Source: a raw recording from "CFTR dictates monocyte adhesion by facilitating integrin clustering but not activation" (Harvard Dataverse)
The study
The authors ask how CFTR, the channel mutated in cystic fibrosis, affects monocyte adhesion and the integrins involved. Flow-chamber recordings were made on three days, with or without the chemokine CCL2 and with 0, 10 or 50 uM CFTR inhibitor.

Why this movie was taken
It is one of many fields recorded to compare monocyte behaviour under flow between these conditions; nobody chose it for what it shows. The cells had 50 uM inhibitor (compound and timing not recorded) and no CCL2 (inferred from labels). The monocytes' source is not recorded for this assay. The paper describes a chamber coated with P-selectin and ICAM-1. Single panel, transmitted light with DIC-like relief; nothing is fluorescently labelled, so integrins cannot be seen. Dark bands at an edge appear to be channel walls. Flow runs right to left (inferred from motion); shear stress and time since flow began are unknown. 30 raw frames, 0.1 s apart (inferred), 0 to 2.9 s; about 0.97 µm per pixel (inferred), field about 500 µm wide. No registration or shading correction. 'Adherence' names the assay, not each cell's behaviour.

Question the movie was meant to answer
How do monocytes given CFTR inhibitor without CCL2 behave on the coated surface under flow?

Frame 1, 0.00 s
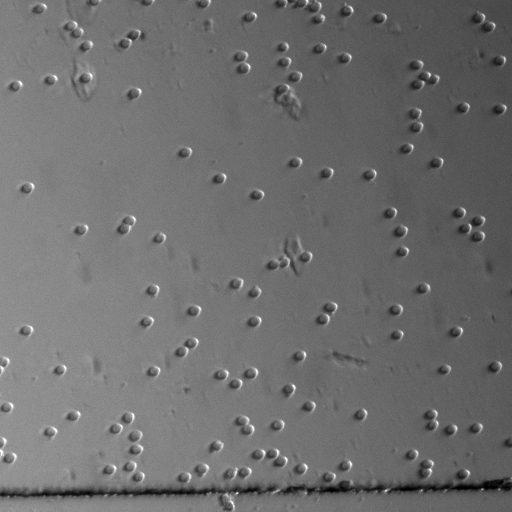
Monocytes are settled on a coated chamber floor that stands in for inflamed endothelium, where cells leave the blood in steps. In other work, PSGL-1 on the leukocyte forms brief, force-bearing bonds with P-selectin, which slow the cell and let it roll. Integrins, chiefly LFA-1 and Mac-1, then bind ICAM-1 and bring it to arrest once signals shift them to extended, high-affinity shapes. CCL2 acting through CCR2 is one such signal. It is absent here, so any firm hold must rest on selectin bonds, on integrins already active, or on activation by P-selectin itself, which in neutrophils extends beta2 integrins close to the bound PSGL-1 within a second (PMC9692129). CFTR inhibition is not an obvious activator: monocytes from people with cystic fibrosis are reported to activate integrins less well on stimulation (PMC8699441).

About 120 cells, each about 12 µm across, lie in sharp focus at the floor, mostly single, with some pairs and short clusters. Neighbours may have captured one another from the flow, or simply landed close together. Nearly all are round and compact with no broad lamellipodium, so they have not spread, as expected of rolling or recently arrested cells. A few flattened, elongated shapes are probably spread cells or remnants. One still frame cannot separate rolling from arrest, and roundness does not report integrin state; displacement along the flow, right to left, will be the test.

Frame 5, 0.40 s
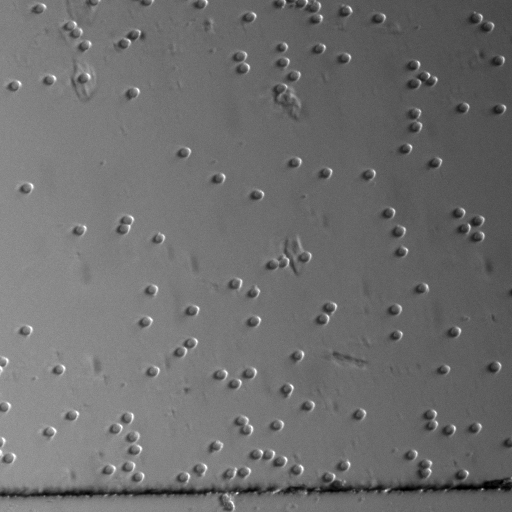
Most monocytes are creeping downstream, which favours slow rolling over firm arrest. In 0.4 s the typical cell moves about 1 µm and three-quarters move 0.5-2 µm, or roughly 1-5 µm/s, while the flattened shapes and surface marks stay put, so this is not stage drift. In other flow chambers, unbound cells near the wall usually travel far faster. Bonds are therefore probably braking these cells: PSGL-1-P-selectin bonds break at the rear as new ones form in front. Intermediate-affinity LFA-1 on ICAM-1 could add drag, but speed alone cannot reveal it, and rotation is not resolved.

The cells are not in step. Two near the channel wall advance about 4 µm, mostly before 0.30 s, one of them closing on its downstream neighbour, while others move only a few tenths of a micrometre; in one touching pair, the upper cell gains about 1.5 µm on its partner. Such differences at similar flow suggest varying bond numbers or chance bond rupture. The slowest cells may only be pausing. The round cell within a flattened outline shifts about 2 µm while the outline stays, so it is a separate monocyte moving over that remnant or spread cell.

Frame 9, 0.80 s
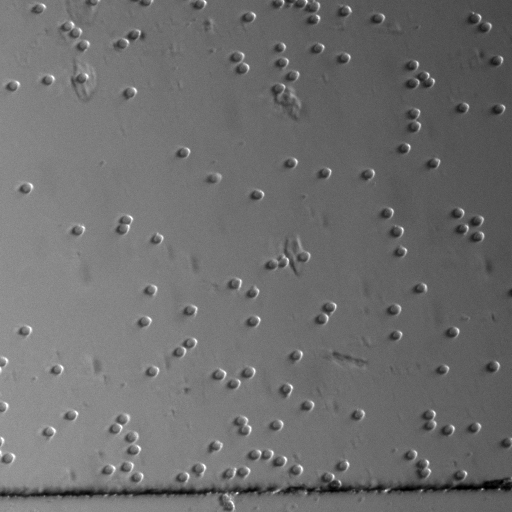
The monocytes keep rolling slowly, but some now advance in steps: a stop-and-go motion that fits adhesion through a small number of short-lived bonds. A single cell upstream of mid-field barely moves for about 0.1 s, then slips roughly 3 µm between 0.50 and 0.70 s and has crisp edges again at 0.80 s. Another, farther downstream, creeps until the last tenth of a second, then jumps more than 2 µm and looks smeared, probably because it moved during the exposure, although lifting slightly off the floor would look similar. Loss of the load-bearing rear bonds, probably PSGL-1-P-selectin, would release a cell until new bonds catch it.

Most cells advance only about 0.5-2 µm, while about ten shift less than 0.3 µm in these 0.4 s. That could be a long pause between bond ruptures or integrin-supported arrest; longer tracking must decide. Near the channel wall, one cell slips about 4 µm toward its neighbour, so clusters can tighten through unequal rolling. I see no settled cell detach into the stream. The stream itself becomes visible at 0.80 s: a faint streak, probably an unbound monocyte, crosses the whole field within one frame, at about 5 mm/s or more. The floor-bound cells move more than a thousand times slower, strong evidence that they are held.

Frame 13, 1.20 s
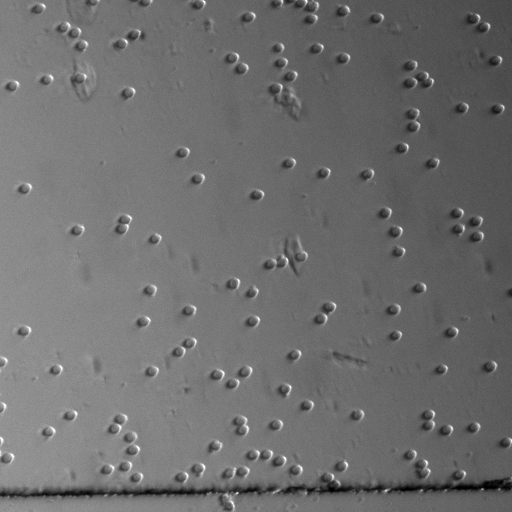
The monocyte that had just slipped loose is caught again by the surface, which shows that the coating can re-bind a fast-moving cell. It covers about 13 µm downstream in 0.1 s, roughly one cell diameter and well over 100 µm/s. It then brakes almost completely and regains crisp edges by 1.00 s, after which it only creeps at about 5 µm/s. Its last load-bearing bonds probably broke, and new PSGL-1-P-selectin bonds formed as fresh membrane met the floor. In neutrophils rolling on P-selectin, the break of a single membrane tether likewise gives a sudden forward jump (PMC4928115). So abrupt a stop, followed by creep, favours selectin tethering over stable integrin arrest, though ICAM-1 binding may contribute.

Smaller slips continue elsewhere: the downstream cell of one pair advances about 5 µm, mostly early on, while its partner moves only about 1 µm, so unequal rolling also pulls neighbours apart. Most monocytes advance 0.5-2 µm. Two cells show no measurable shift since 0.00 s: an isolated one near mid-field and one lying against a fixed dark spot. A long pause and arrest both remain possible for them.

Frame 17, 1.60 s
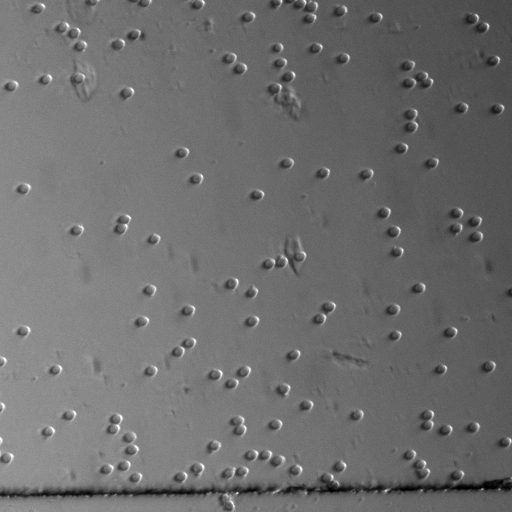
The monocytes keep rolling under restraint, and no cell slips by a whole diameter this time, so the earlier break-and-recapture was a rare event against steady creep. Most advance 0.5-2 µm in 0.4 s. The fastest, the upper cell of a touching pair near the channel wall, covers about 4.5 µm, mainly in the first 0.3 s, while its partner moves about 1 µm and the two stay in contact. Bonds are probably turning over faster beneath that cell, or it is partly rolling around its partner. Another nearby pair advances about 2.5 µm together, so contact does not by itself set speed.

The isolated cell near mid-field still shows no measurable shift, now for the full 1.6 s since the start. That lengthening stillness makes integrin-supported arrest somewhat more plausible without CCL2, but 1.6 s remains compatible with a pause on long-lived selectin bonds. No untreated cells are shown, so none of this can be assigned to CFTR inhibition.

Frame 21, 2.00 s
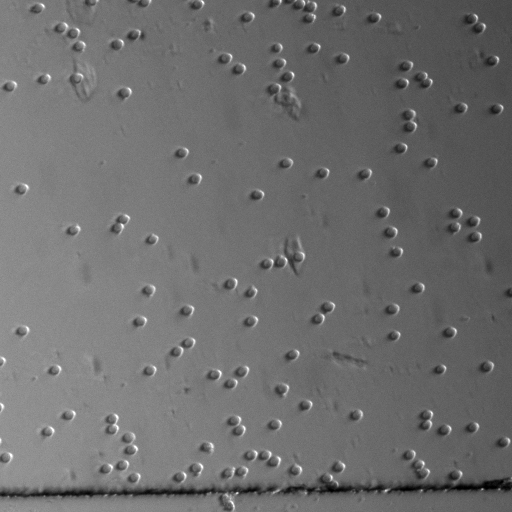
A few monocytes slip faster while most keep creeping 0.5-2 µm, so restraint is still set cell by cell. One single cell near the channel wall loosens progressively: it barely moves at first, then speeds up to nearly 30 µm/s, covering roughly 7 µm in all. Its relief blurs at 1.90 s, and small surface lumps that had kept their places until then shift round toward its upstream side, which fits the cell rolling over, although slight lifting is possible. Such a gradual slip suggests weakening restraint, perhaps bonds failing in series or a membrane tether lengthening, rather than one sudden release. It is not yet visibly re-caught.

Upstream, a cell beside a small cluster also moves about 6-7 µm, fastest around 1.80 s, then slows, as expected if new bonds catch it.

The isolated mid-field cell still shows no measurable shift, now for about 2 s; the only other clearly motionless cell sits against the dark spot. Integrin-supported arrest gains some weight, though long-lived selectin bonds remain possible; neither cell visibly spreads.

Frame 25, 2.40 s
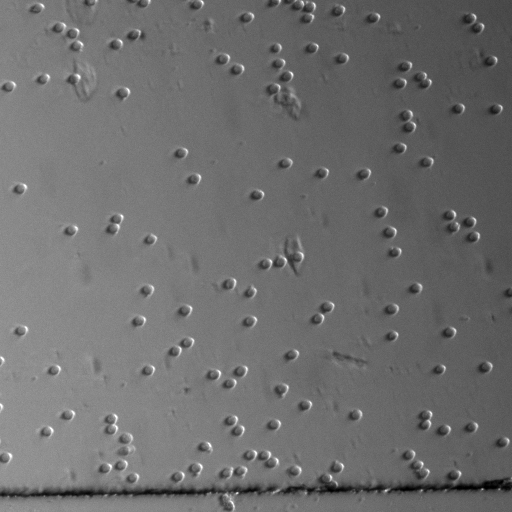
The monocytes keep creeping mostly 0.5-2 µm per 0.4 s, and the coating again catches a loosening cell. The single cell near the channel wall that had sped up now appears held: it advances only about 2 µm and its relief is crisp again, consistent with new bonds forming before it escaped. Close by, another cell creeps only about 1.5 µm in 0.3 s, then slips about 4 µm in the last 0.1 s, leaving a doubled outline because it moved during the exposure.

Contact does not lock neighbours together. In a loose group of four, one monocyte moves about 6 µm in small increments, shifting past a neighbour that moves only about 1 µm. A touching pair turns as its upper cell covers about 6 µm and the lower about 4 µm. Each cell's own bonds to the floor probably dominate, though cell-cell contact may steer these paths.

The isolated mid-field cell has now been still for about 2.4 s without spreading, adding modest support for integrin-backed arrest.

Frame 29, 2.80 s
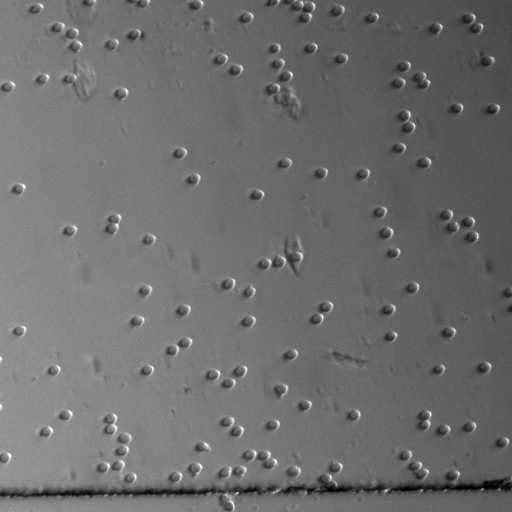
The coating now appears to capture a monocyte from the stream, the step that precedes rolling. At 2.60 s a faint streak runs in along the floor from the upstream field edge to a settled pair on the side opposite the channel wall, then turns broader and stronger just past the pair, so the incoming cell slows sharply as it grazes or passes them. By 2.70 s it is in crisp relief about 35-40 µm downstream of the pair, which keeps its place. It creeps only about 2 µm to 2.80 s. Contact with the pair may have braked it, a form of secondary capture, before PSGL-1-P-selectin bonds tethered it to the floor; 0.1 s cannot show a lasting hold. Other streaks cross the field at 2.50 and 2.60 s without stopping, so most passing cells are not caught.

The cell with the doubled outline is crisp by 2.50 s and then only creeps, another rapid re-catch. The monocyte on the flattened outline advances about 3.5 µm and carries most of its body beyond the downstream edge, confirming a separate cell. Most others creep 0.5-2 µm. The isolated mid-field cell stays still and round for the full 2.8 s so far, so arrest remains plausible but unproven.

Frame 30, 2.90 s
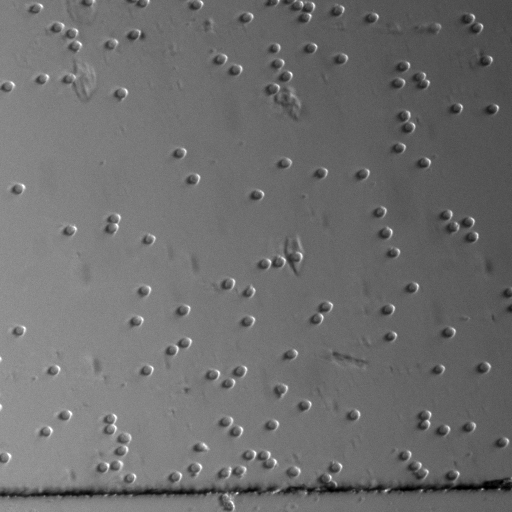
The newly arrived monocyte breaks loose again, so it was held by a transient tether, not at the start of stable rolling. Its relief fades near its holding place, and a faint streak extends about 20 µm downstream, as if it held for part of the exposure and then left at 200 µm/s or more. A lifetime of about 0.2 s suits a few P-selectin-PSGL-1 bonds failing before others form; the movie ends too soon to show any recapture.

Other monocytes stay restrained, nearly all shifting less than 1 µm in this 0.1 s. The single cell near the channel wall that slipped earlier is among the faster ones again, moving about 1.4 µm with a pointed upstream end, possibly a stretched membrane tether or an attached lump turned to that side. The isolated mid-field cell remains round and still.

Under inhibitor without CCL2, this field therefore shows mainly slow rolling, rare slips and two possible arrests. Integrin state and CFTR's contribution cannot be judged without labels and untreated controls.

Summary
Monocytes in flow are captured by P-selectin, roll as bonds break at the rear and form in front, and arrest when activated integrins hold ICAM-1; that sequence is known from other work. Here about 120 compact monocytes stay restrained on the floor for 2.9 s. Most creep downstream at about 2-4 µm/s, while the flattened remnants keep their places. Faint streaks, probably unbound cells, cross the field at several mm/s, about a thousand times faster, so the creeping cells must be held. This is probably slow rolling; surface lumps shift on one cell as it slips, but rotation is not measured.

Restraint sometimes fails and returns. One cell slips just after 0.80 s, covers about 13 µm in 0.1 s, and is crisp and almost stopped by 1.00 s. Another, near the channel wall, speeds up before 2.00 s and is slowed again by 2.40 s. A cell from the stream brakes beside a settled pair at 2.60 s, is held from about 2.70 s and leaves by 2.90 s. One isolated mid-field cell and one beside a dark spot never measurably move. No round cell visibly spreads, so the system remains mostly in the rolling stage.

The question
Partly. In this field, monocytes given 50 µM inhibitor without CCL2 mostly creep slowly: over 2.9 s most move 5-13 µm (median 8 µm, or 2.8 µm/s), two move 20 µm or more, and two stay still. The slip and re-catch (0.80-1.00 s) and the brief hold (2.70-2.90 s) suggest short-lived bonds. The motionless mid-field cell allows integrin-backed arrest without CCL2, but 2.9 s is too short to prove it. The movie alone cannot say whether inhibition changed anything. Other fields from the same day give no clear sign: without CCL2, the median creep is 2.6 and 2.9 µm/s in two untreated fields and 2.2 and 3.1 µm/s in two more inhibitor fields. One CCL2 field without inhibitor creeps more slowly, 2.0 µm/s, but these are single fields of unknown shear with unlabelled integrins.

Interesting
1. Near neighbours differ sharply. In one pair, one monocyte stays put over 2.9 s while its partner moves about 13 µm away. The still cell could have more active integrin, or be stuck to the adjacent dark spot. The difference is certain, the cause is not. Test: longer tracking with activation-specific LFA-1 and Mac-1 antibodies, then integrin blockade.

2. The incoming cell slows just as it passes a settled pair and is held 35-40 µm beyond it. The timing suggests that contact with bound neighbours helps capture, but it is one event and the floor alone could have braked it. Low confidence. Test: compare captures beside and away from settled cells, with and without L-selectin or PSGL-1 blockade.

3. One monocyte crosses a flattened outline, moving about 16 µm without stopping, about twice the median speed, and another moves onto a second outline at an ordinary 3.3 µm/s. So the remnants do not visibly trap cells, and one may offer less hold than the bare coating. The movement is clear, the reason is a guess. Test: stain the outlines for PSGL-1 and L-selectin, and compare speeds on and off them.

